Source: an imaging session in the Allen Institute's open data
# A motor cortex neuron that earned water in bursts and fired longest between trials

For 17 minutes, one neuron in a mouse's motor cortex controlled a water spout. When the cell fired during a trial, the spout moved towards the mouth, and 39 of 70 trials ended in a drink. Yet the cell's most sustained firing earned nothing. Nine times, eight of them after a reward, it kept firing between trials, for up to about 20 seconds. Because the next trial could not begin until it stopped, it blocked the very task it was meant to perform.

Rewarded bursts came among active neighbours, in a brain that was being jostled, presumably by body movement. The long bouts came among quieter neighbours, in a brain that was almost still, as it usually was between trials. The cell had produced similar bouts at rest, so they look like an existing habit that the rules of the task turned into a handicap.

## The circuit and the task

Layer 2/3 of primary motor cortex combines input from sensory cortex, frontal cortex and thalamus. Its pyramidal neurons excite one another, recruit local inhibition and drive the deeper layers that send commands out of the cortex. Ordinarily nobody knows which of these cells must change for a skill to improve. A brain-computer interface settles the question by making reward depend on one chosen cell, the conditioned neuron. In published work with this task, mice improve within tens of trials, the conditioned neuron changes more than most of its neighbours, and local connections change too (Daie and colleagues, bioRxiv preprint, 2026).

Here the animal was an eight-month-old, head-fixed female whose excitatory neurons made the calcium indicator GCaMP6s. Twenty-four hand-picked cells, 125 micrometres deep, were imaged about 19 times a second, first during six minutes of rest and later during the task. Activity is given as the percentage by which fluorescence exceeded a cell's baseline. Noise makes a nearly silent cell read about 10%, and the indicator stretches each burst of spikes over a second or more.

Each trial began with the spout withdrawing and a tone sounding. Whenever the conditioned neuron rose more than about 75% above baseline, it drove the spout forward. It had ten seconds to bring the spout six millimetres, about eleven steps, after which a lick released water. Noise sometimes crossed the threshold too, and even a typical miss gained five steps. The threshold never changed. The spout's control signal followed this cell far more closely than any other (correlation 0.86, against at most 0.27).

Every trial, rewarded or not, ended with a pulse of blue light, typically 2.4 seconds long, during which the cells could not be seen. The next trial then waited until the conditioned neuron had been quiet for half a second. The records do not say what the light was meant to act on, and there were no trials without it, so all the task results describe a circuit receiving those pulses.

## One cell, two settings

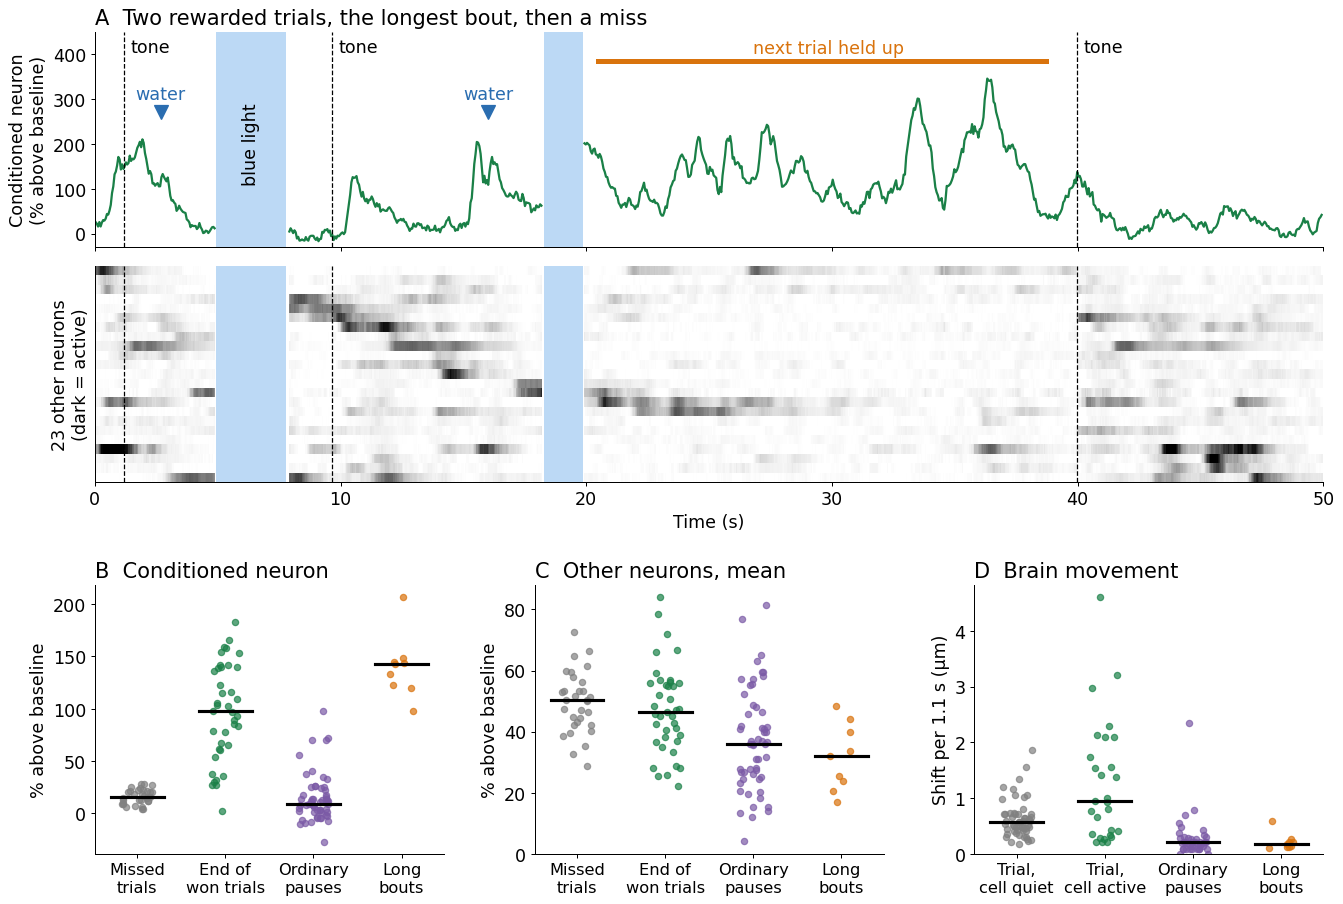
**1. Nine bouts between trials held almost half of the conditioned neuron's above-threshold activity.** Panel A shows the longest bout, and panel B compares all nine with trials and with ordinary pauses between trials. Each bout delayed the next trial by more than three seconds, the longest by 18. The cell averaged 143% above baseline in the bouts, compared with 97% in the second or so before the spout arrived. Together the bouts filled 9% of the usable recording but held 46% of its above-threshold signal. All 70 trials together held 37%.

The rules create much of this contrast, since firing ends a trial and prolongs a wait. In the second after the light, which every pause included, the cell averaged 32%, just as it did during trials.

Long bouts followed 8 of 38 rewarded trials and 1 of 31 misses. A second miss fell just short of the three-second mark, but waits in general were also longer after rewards (p = 0.008). Most bouts were not a continuation of the rewarded burst, because the cell had dropped to an average of 25% before the light came on. Nor were they licking: all nine contained a single lick between them. Light alone is a poor explanation. After misses, the cell's activity was much the same before and after the pulse (20% and 23%), and longer pulses did not bring longer waits. An interaction between light and reward remains possible.

The cell needed neither light nor water to fire this way, however. The six minutes of rest contained about nine stretches that would have held up a trial for more than three seconds, the longest for about 17. One guess is that the cell fires with a posture the mouse sometimes holds, especially after drinking. Another is that recurrent excitation briefly sustains itself when the circuit is otherwise quiet. The bouts did not clearly help or harm the next attempt, which succeeded four times out of nine.

**2. The conditioned neuron fired both when the circuit was busy and when it was quiet.** The other 23 cells averaged 48% just before reward and 31% during long bouts (panel C). Nine were reliably less active in the bouts, and only one was more active. One cell dropped from 83% to 3%, another from 54% to 3%. Without the conditioned neuron, the neighbours' pattern correctly identified 8 of 9 bouts and 30 of 39 rewarded bursts, each judged from the remaining examples.

Brain movement differed as well (panel D). When the conditioned neuron was active during a trial, with no licks detected, the tissue shifted a median of 0.9 micrometres between measurements taken about a second apart, some of which could be vibration from the spout's motor. It shifted 0.6 micrometres when the cell was quiet during a trial, and only 0.17 in the long bouts. The cell was thus bright both when the tissue moved most and when it moved least, which argues against an optical artefact. Displacement accounted for only about 3% of the variance in its signal.

This calm was not special to the bouts. In the 55 ordinary pauses, when the conditioned neuron averaged only 15%, the neighbours stood at 37% and the tissue shifted 0.21 micrometres, neither reliably different from the bouts. Stillness therefore does not explain why a bout occurred. Trials probably stir the circuit by making the mouse move, since movement signals are widespread in the mouse brain and especially strong in motor regions (Wang and colleagues, Nature Neuroscience, 2025). The conditioned neuron could fire with or without that stir.

In seven of the nine bouts, the neighbours became more active as the conditioned neuron stopped, before any tone had sounded. Across all nine, their mean rose from 31% to 56%. A guess is that some new input recruits the local population, and its inhibition, and so ends the bout. The tissue moved by more than a micrometre at only two of these endings, and the limbs were not tracked, so that input need not be a movement.

## What changed with practice

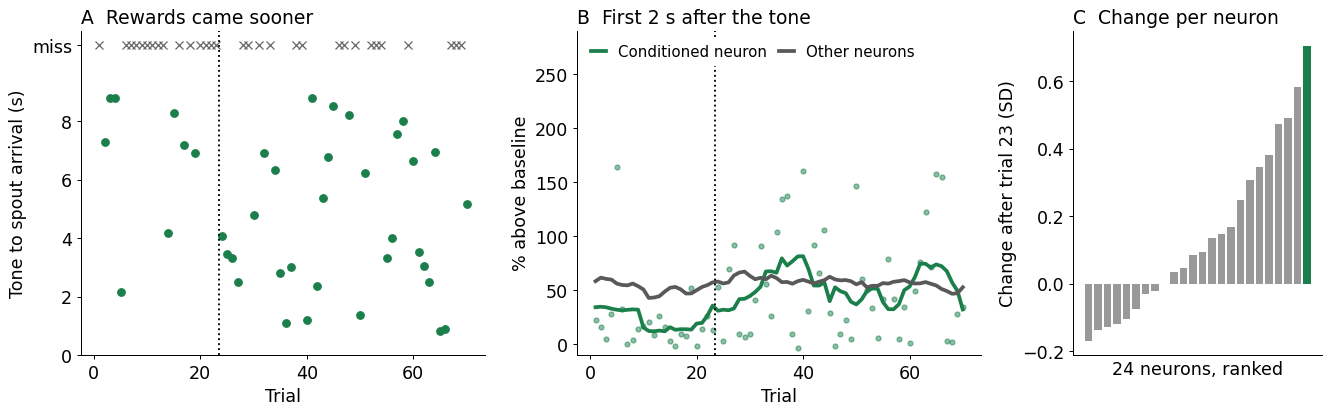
**3. Bursts came sooner and more often, but were no larger.** Performance was better from about six minutes into the task. The mouse won 8 of the first 23 trials (35%) and 31 of the remaining 47 (66%). On successful trials, the median time to bring in the spout fell from 7.2 to 4.0 seconds. Successes in under four seconds rose from 1 in 23 trials to 15 in 47, and rewards per minute doubled from 1.4 to 2.8. The step is only suggestive, because successes came in streaks and the dividing point was chosen afterwards. Shuffling blocks of trials produced as large a step in completion time about 8% of the time.

Bursts rose from about four to eight per minute of trial time. The rewarded burst itself hardly changed, as might be expected with a fixed distance to cover. It peaked at 173% above baseline in the early trials and 179% later, and on average it was highest 0.7 seconds before the water. Activity in the first two seconds after the tone rose from 22% to 55%, while the other cells went from 51% to 58%. The conditioned neuron's baseline brightness was the same in both periods, so drift did not carry it over the threshold.

Most of that gain was in place before the tone. In the preceding half second, after the waiting rule had been satisfied, the cell averaged 10% in early trials and 40% in later ones. Its further rise after the tone barely changed, at 11 and then 14 percentage points.

The evidence that this was learning aimed at one cell is modest. Relative to its own variability, the conditioned neuron changed more than any other cell, but several neighbours were not far behind (panel C). Its early activity also came in streaks, and the increase was not reliable once those streaks were allowed for (p = 0.15). The mouse won four of its first five trials and lost three of its last four, so fluctuating motivation could contribute.

The cell thus seems to have become more likely to be firing already when a trial began. That could reflect anticipation, or an after-effect of more frequent rewards. Daie and colleagues propose that local plasticity routes preparatory activity towards the conditioned neuron. Their conditioned neurons, however, mainly increased their activity just before reward and changed little before or early in the trial, which is where this cell gained.

## The circuit follows the cycle of the trial

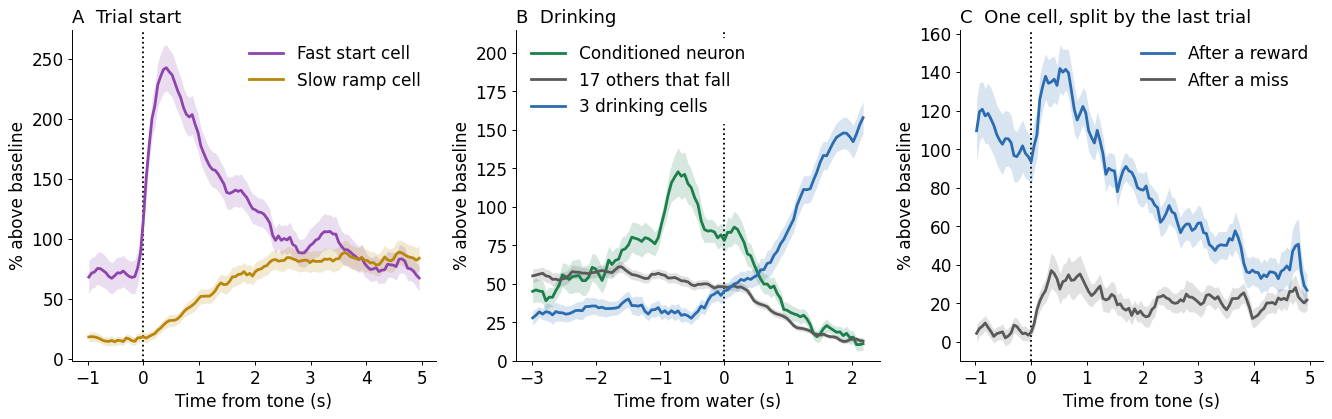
**4. The start of a trial recruited over half the cells, at very different speeds.** Fifteen of the 24 cells increased their activity in the first second, and one decreased it. Only seven rose by more than 20 points, and the smallest rises could be stray fluorescence from surrounding tissue. The strongest responder reached half its rise about 0.1 seconds after the tone and peaked at 0.4 seconds, near 245% above baseline (panel A). It responded on 54 of 69 trials and showed no reliable weakening over the session. Another cell took a full second to get halfway and then held a plateau for several seconds.

The spout withdrew less than 0.2 seconds before the tone, too close to separate the two by timing. After misses, however, the fast cell's response grew with the distance the spout had to retreat, from about 60 points for three steps or fewer to about 180 for seven or more. It may therefore be reporting the spout's movement or the mouse's reaction to it. The slow cell looks more like part of a sustained effort. These responses give the local circuit both a brief marker of the trial's start and a lasting signal that it is under way, either of which plasticity could connect to the conditioned neuron.

**5. Drinking quietened three quarters of the cells and recruited a separate few.** After water arrived, the mouse licked nearly eight times a second for about three seconds. Within about two seconds, 18 of the 24 cells, including the conditioned neuron, had fallen from an average of 56% to 16% (panel B). That is half their average level at rest. The group's activity dropped after every one of the 39 rewards, before the blue light came on. At the same times in missed trials it stayed level, at 52% and then 51%, so the fall was not just the fading of the start response.

Three cells went the other way, climbing from 35% to 136%. They reached half their rise 0.8 to 1.3 seconds after the water, well into the run of licks, and each responded on roughly half to three quarters of rewards. They are too late to be initiating licking and could instead reflect continued mouth movement, swallowing or the reward itself.

The likely explanation is a switch of action. Whatever the mouse does to bring in the spout stops when it drinks, and the cells involved lose their drive. Local inhibition may deepen the fall, but calcium signals cannot separate inhibition from lost excitation. A general change in brightness would not readily explain cells moving in opposite directions with different delays.

**6. The circuit began each trial marked by the previous outcome.** Just before the tone, about seven seconds after any reward, eight cells differed according to whether the last trial had succeeded. Five were more active after a reward and three after a miss. The clearest stood at 109% after rewards and 6% after misses, and the difference lasted several seconds into the new trial (panel C). This was fresh activity, arising during or just after the light, because the same cell had been down at 14% during drinking. The fast start cell behaved similarly, at 126% versus 11%.

Among trials that began without a hold-up, the neighbours' activity revealed the previous outcome in 47 of 55 held-out cases. With outcomes shifted to the wrong trials, the best score was 35. Six of the eight cells kept their difference when trials with recent licks were left out.

Outcome signals that carry into the next attempt have been described in mouse motor cortex (Levy and colleagues, Neuron, 2020), and could help a circuit repeat what worked. Here they need not be a memory. After a success the mouse has just swallowed and the spout is still close, so its body and surroundings differ too. The neighbours' activity before the tone also did not reliably predict whether the coming trial would succeed.

## Partners, opponents and rest

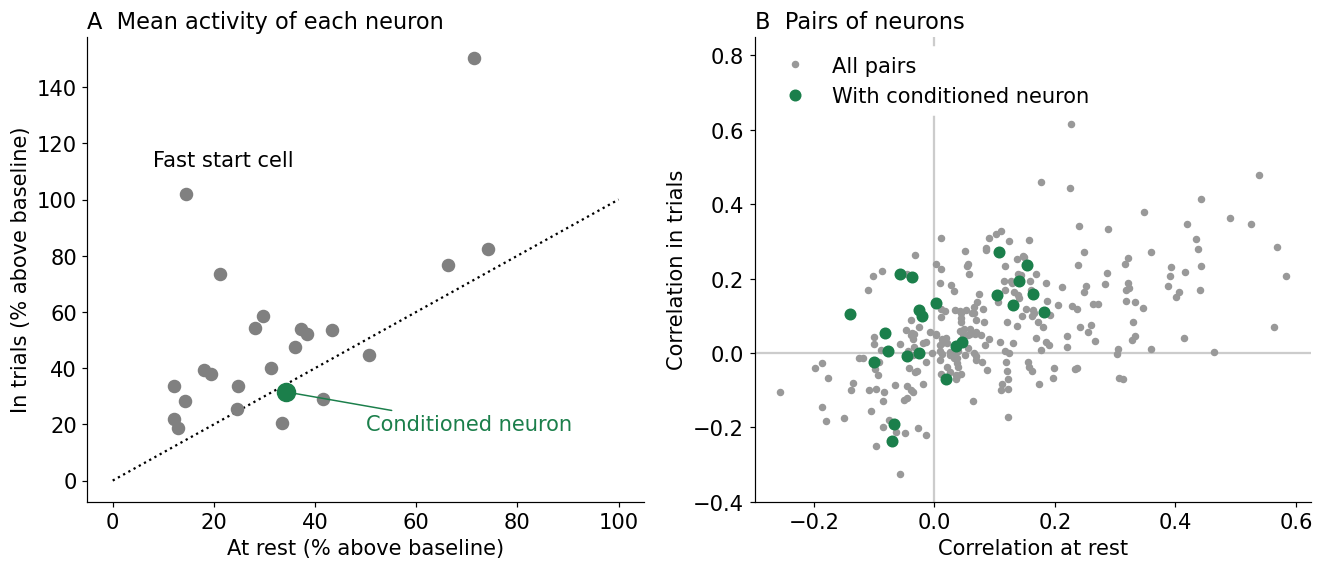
**7. The conditioned neuron had weak partners and two opponents.** Misses were not periods when the whole circuit shut down. The neighbours averaged 50% on missed trials, as much as just before a reward, while the conditioned neuron averaged only 16%. What differed was which cells were active.

Beyond their shared response to the start of the trial, seven neighbours fluctuated with the conditioned neuron more than chance allowed, with correlations of only 0.16 to 0.22. Two fluctuated against it, at −0.20 and −0.23. These two were about twice as active on misses as on successes: 94% versus 44% for one, and 65% versus 31% for the other. Over the first four seconds of trials that lasted that long, the gap narrowed to about 1.4-fold and was reliable for only one of them.

The opponents may belong to a different action, one that does not engage the conditioned neuron. They might also compete with it through shared inhibitory cells. Their correlations with it were only −0.07 at rest, which fits competing actions somewhat better than a fixed antagonism.

**8. Much of the circuit's organisation was present at rest, where the conditioned neuron was already a soloist.** Pairs that fired together at rest tended to do so in trials (panel B). Across all 276 pairs, the two sets of correlations agreed at 0.52, beyond any shuffle of cell identities. For comparison, the two halves of the task agreed with each other at 0.65. The resemblance to rest was equally strong in the first and second halves (0.48 and 0.47), so practice brought no sign of wholesale reorganisation. Stable shared inputs and local connections probably account for this, although stray fluorescence from surrounding tissue could add to it.

Relative to their own baselines, 20 of the 23 neighbours were more active in trials than at rest, and their mean rose from 33% to 51% (panel A). The cells had dimmed by about a sixth in between, and allowing equally for this in all of them lowers the count to 15. The fast start cell went from 14% to 102%. The conditioned neuron was one of the exceptions, averaging 34% at rest and 32% during trials. At rest it largely ignored the population, with a correlation of 0.04 against a median of 0.30 for the other cells. It was also active then while the brain was nearly still, so firing in stillness preceded this block of conditioning.

Its resting activity would have been enough to bring in the spout in roughly a third to a half of ten-second stretches once the dimming is allowed for, and in 50 to 60% otherwise. The mouse's early success rate of 35% therefore need not reflect any control. The later 66% exceeds the first estimate but is not clearly above the second.

## What this suggests

These observations come from one mouse and 24 selected cells, and the most unusual rests on nine bouts. They show a neuron that was capable of far more firing than the task demanded. It supplied that firing unreliably when a trial called for it, and sometimes abundantly at rest or once the trial was over.

A reasonable guess is that the difficulty lay in access. Trials pushed the circuit into an active state that raised most cells but left this one's average unchanged. That may be by design, since in the published task conditioned neurons are chosen for being active yet only weakly driven by the start of a trial. Improvement would then consist of finding an action or input that recruits the cell at the right moment. If so, how easily a neuron can be conditioned should depend on the states in which it naturally fires, as well as on how much it fires.

